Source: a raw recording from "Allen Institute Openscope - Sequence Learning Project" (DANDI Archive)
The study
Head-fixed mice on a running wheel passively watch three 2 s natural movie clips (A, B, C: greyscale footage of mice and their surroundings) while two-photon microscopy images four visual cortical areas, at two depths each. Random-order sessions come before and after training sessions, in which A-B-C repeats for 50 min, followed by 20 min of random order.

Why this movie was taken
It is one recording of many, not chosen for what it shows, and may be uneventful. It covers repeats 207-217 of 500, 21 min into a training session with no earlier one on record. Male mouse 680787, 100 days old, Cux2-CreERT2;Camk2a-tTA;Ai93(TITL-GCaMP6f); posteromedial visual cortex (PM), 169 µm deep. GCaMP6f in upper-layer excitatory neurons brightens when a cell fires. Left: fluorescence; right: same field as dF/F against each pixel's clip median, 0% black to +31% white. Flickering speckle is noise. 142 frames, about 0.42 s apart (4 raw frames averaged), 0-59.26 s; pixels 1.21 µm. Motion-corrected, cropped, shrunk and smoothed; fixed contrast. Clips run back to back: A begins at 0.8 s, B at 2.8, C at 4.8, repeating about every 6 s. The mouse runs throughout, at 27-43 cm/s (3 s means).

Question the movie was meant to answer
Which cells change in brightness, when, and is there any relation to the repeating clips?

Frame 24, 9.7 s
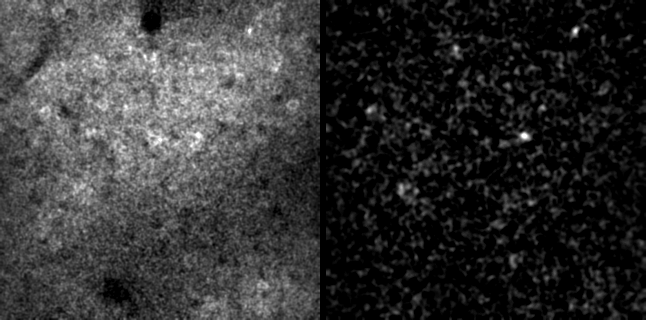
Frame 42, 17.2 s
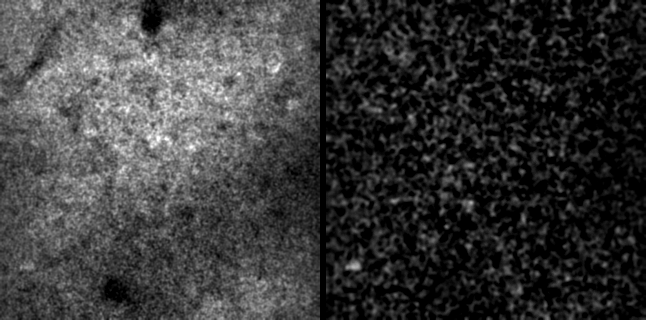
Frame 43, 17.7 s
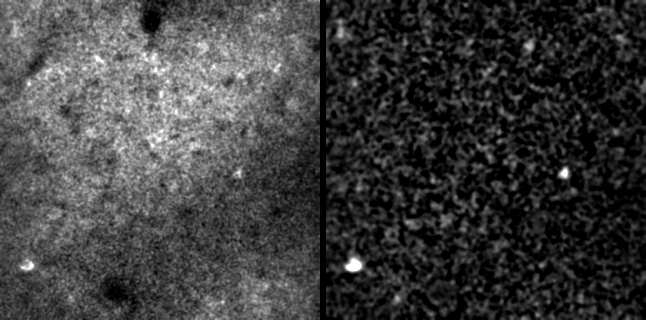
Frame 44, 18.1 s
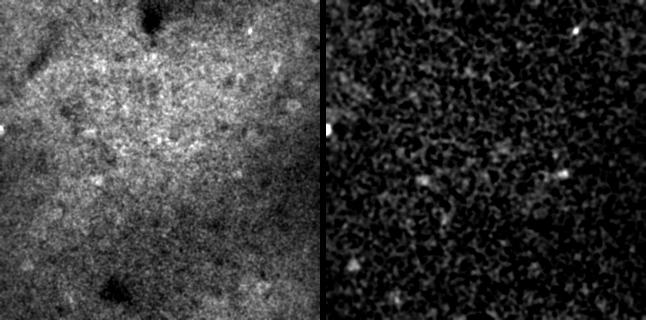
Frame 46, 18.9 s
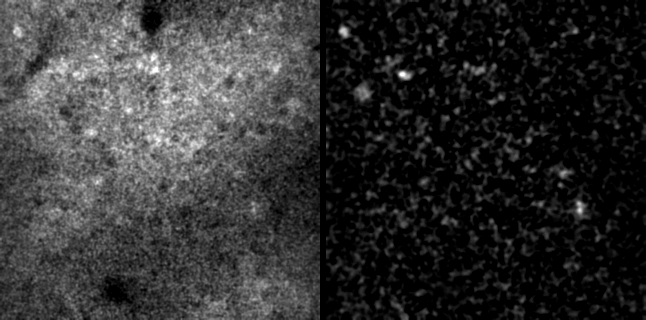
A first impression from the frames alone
Diffuse neuropil signal may follow the clips: low in A, higher in parts of B and C. The notes treat the background swings as unexplained or tied to early B. Across the sampled frames, most A frames are among the darkest (8.4, 13.4, 20.2, 25.2, 31.9, 38.7, 43.7-44.1, 50.4 s). Many C frames are raised (17.2-18.1, 41.6, 48.8, 53.0-53.8, 59.3 s). Exceptions exist: A is bright at 1.7 s, and C is fairly dark at 11.8 and 30.3 s. Neuropil sums many labelled dendrites and axons, so a clip-locked component would be a population or input signal separate from the sparse somas. Screen light reaching the detector or clip luminance could mimic it. The pattern was judged by eye from selected frames.

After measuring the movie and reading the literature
Background flicker is partly screen light, not brain
The faint background brightening that follows the repeating film clips is real but small, and about half of it behaves like stimulus-screen light reaching the microscope's detector, while the tissue-related remainder is weak and has a different pattern the next day in the same mouse.

Two tests that would settle the cause could not be run: comparison with the clips' luminance, and averaging over all 500 repeats. What follows rests on one-minute excerpts.

The first reader saw the diffuse background darker in clip A and brighter in parts of B and C. Measured over all 142 frames this is true but small: background varies by about 1%, clip means are A -0.36%, B +0.09%, C +0.23%, and A is below C in 7 of 9 cycles (p = 0.028). Some neighbouring periods fit as well, and a few cited frames were mislabelled or not especially dark.

Neuropil sums many dendrites and axons, so a clip-locked signal could be a population response; screen light entering the detector could mimic it. Tissue signal should scale with local brightness, whereas leaked light should add the same amount everywhere.

In 5 of 6 movies, from 3 of 4 mice, dark pixels follow a common clip waveform derived from other recordings (one-sided p = 0.0005-0.008). Here its size is nearly flat across brightness (ratio 1.29, CI 0.47-1.85), while fluctuations not tied to clips scale by 2.51. The leak is far larger in another mouse's random-order recording. There, its within-trial variation is smaller in all 7 static-grey trials than in any of 22 clip trials, and it covers vessels and tissue alike. The same test is uninformative in this mouse, which has only two grey trials, and rec_16015212 does not show the waveform (p = 0.79). The additive, shared offset is seen; that it is screen luminance, and how it enters, is inferred.

A weak brightness-proportional part remains: A -0.57%, C +0.79% (p = 0.007), roughly half of the A-to-C difference (inference). It does not resemble the leak (r = -0.02), but stricter masking of cells leaves p = 0.076 here and 0.45 next day, and with the looser mask the next day's preference is reversed. Faint cells and focus are not excluded. So a real clip-driven neuropil signal is possible in this movie but not established.

Visually driven neuropil is known in mouse V1 (PMC5519560), and light artefacts from visual stimulators are a stated problem of two-photon imaging (PMC9041195). No paper from this dataset was found. What is left is practical: clip-locked background or weak-cell analyses of these raw movies should first remove an additive offset, about 0.25% of raw signal per template SD here and 1.7-3.6% in rec_16015686. Whether the authors' processed traces already do so was not tested.

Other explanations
Pure neuropil signal (about 5%): against, because the shared part is near-flat across brightness, common to 3 of 4 mice in three areas, and almost still during static grey in rec_16015686.
Pure light leak plus noise (about 40%): for, because the neuropil residual after removing the external template is not significant (p = 0.17) and strict masking removes the gain lock (p = 0.076). Against, because with the looser masks the gain is locked (p = 0.007, 0.011), and neuropil minus this movie's own darkest pixels gives p = 0.043.
Faint active cells: split-half reliability of the gain waveform falls from 0.46 to 0.28 with the stricter mask, next day from 0.38 to 0.03. Likely contributes.
Focus change: not excluded for the gain part (gain against sharpness r = 0.75; brighter tissue raises both). It cannot give a flat offset. Lateral motion is not clip-locked.
Running and pupil: untested within a clip; running is supplied only as 3 s means, pupil not at all.
Blood flow: would scale with tissue signal, so does not explain the flat offset.

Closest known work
Nearest for the artefact: PMC9041195 (opened, passages). Same: it states that stimulation light can interfere with two-photon fluorescence detection and cause light artefacts. Differs: an LED stimulator for fish and fly; no mouse monitor and not this dataset. Left as new: only that this dataset's raw movies carry such an offset.
Nearest for the biology: PMC5519560 (opened, passages). Same: visually driven, reliable neuropil signal in mouse V1. Differs: gratings, no clip sequence, no screen-light component in the passages read.
PMC10192216 (opened, passages): another OpenScope two-photon dataset with a monitor 10 cm from the eye; my word search returned no passage on leak or shielding.
PMC8397750 (not opened, abstract only): single V1 neurons' responses to repeated natural movies change in gain across weeks.

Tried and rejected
Vessel lumen as the sole leak control: display clipping at 652.8 raw shrinks the darkest bin (1.2 against 2.0-2.9 raw elsewhere), so brightness bins and an external template were used.
Lateral-motion artefact: rejected.
A-low/C-high as a stable property of the clips: rejected, reversed next day in the same field.
Not possible here: clip luminance, pupil, all 500 repeats, unaveraged raw frames.
Processing: four-frame averaging, smoothing, fixed contrast, gamma (inverted before analysis) and a constant median baseline cannot create a clip-locked offset by themselves (inference). Clipping affects about 0.5% of pixels. Averaging to 0.42 s prevents a test of response latency or row banding, and the one-minute excerpt limits the count to 9 cycles.

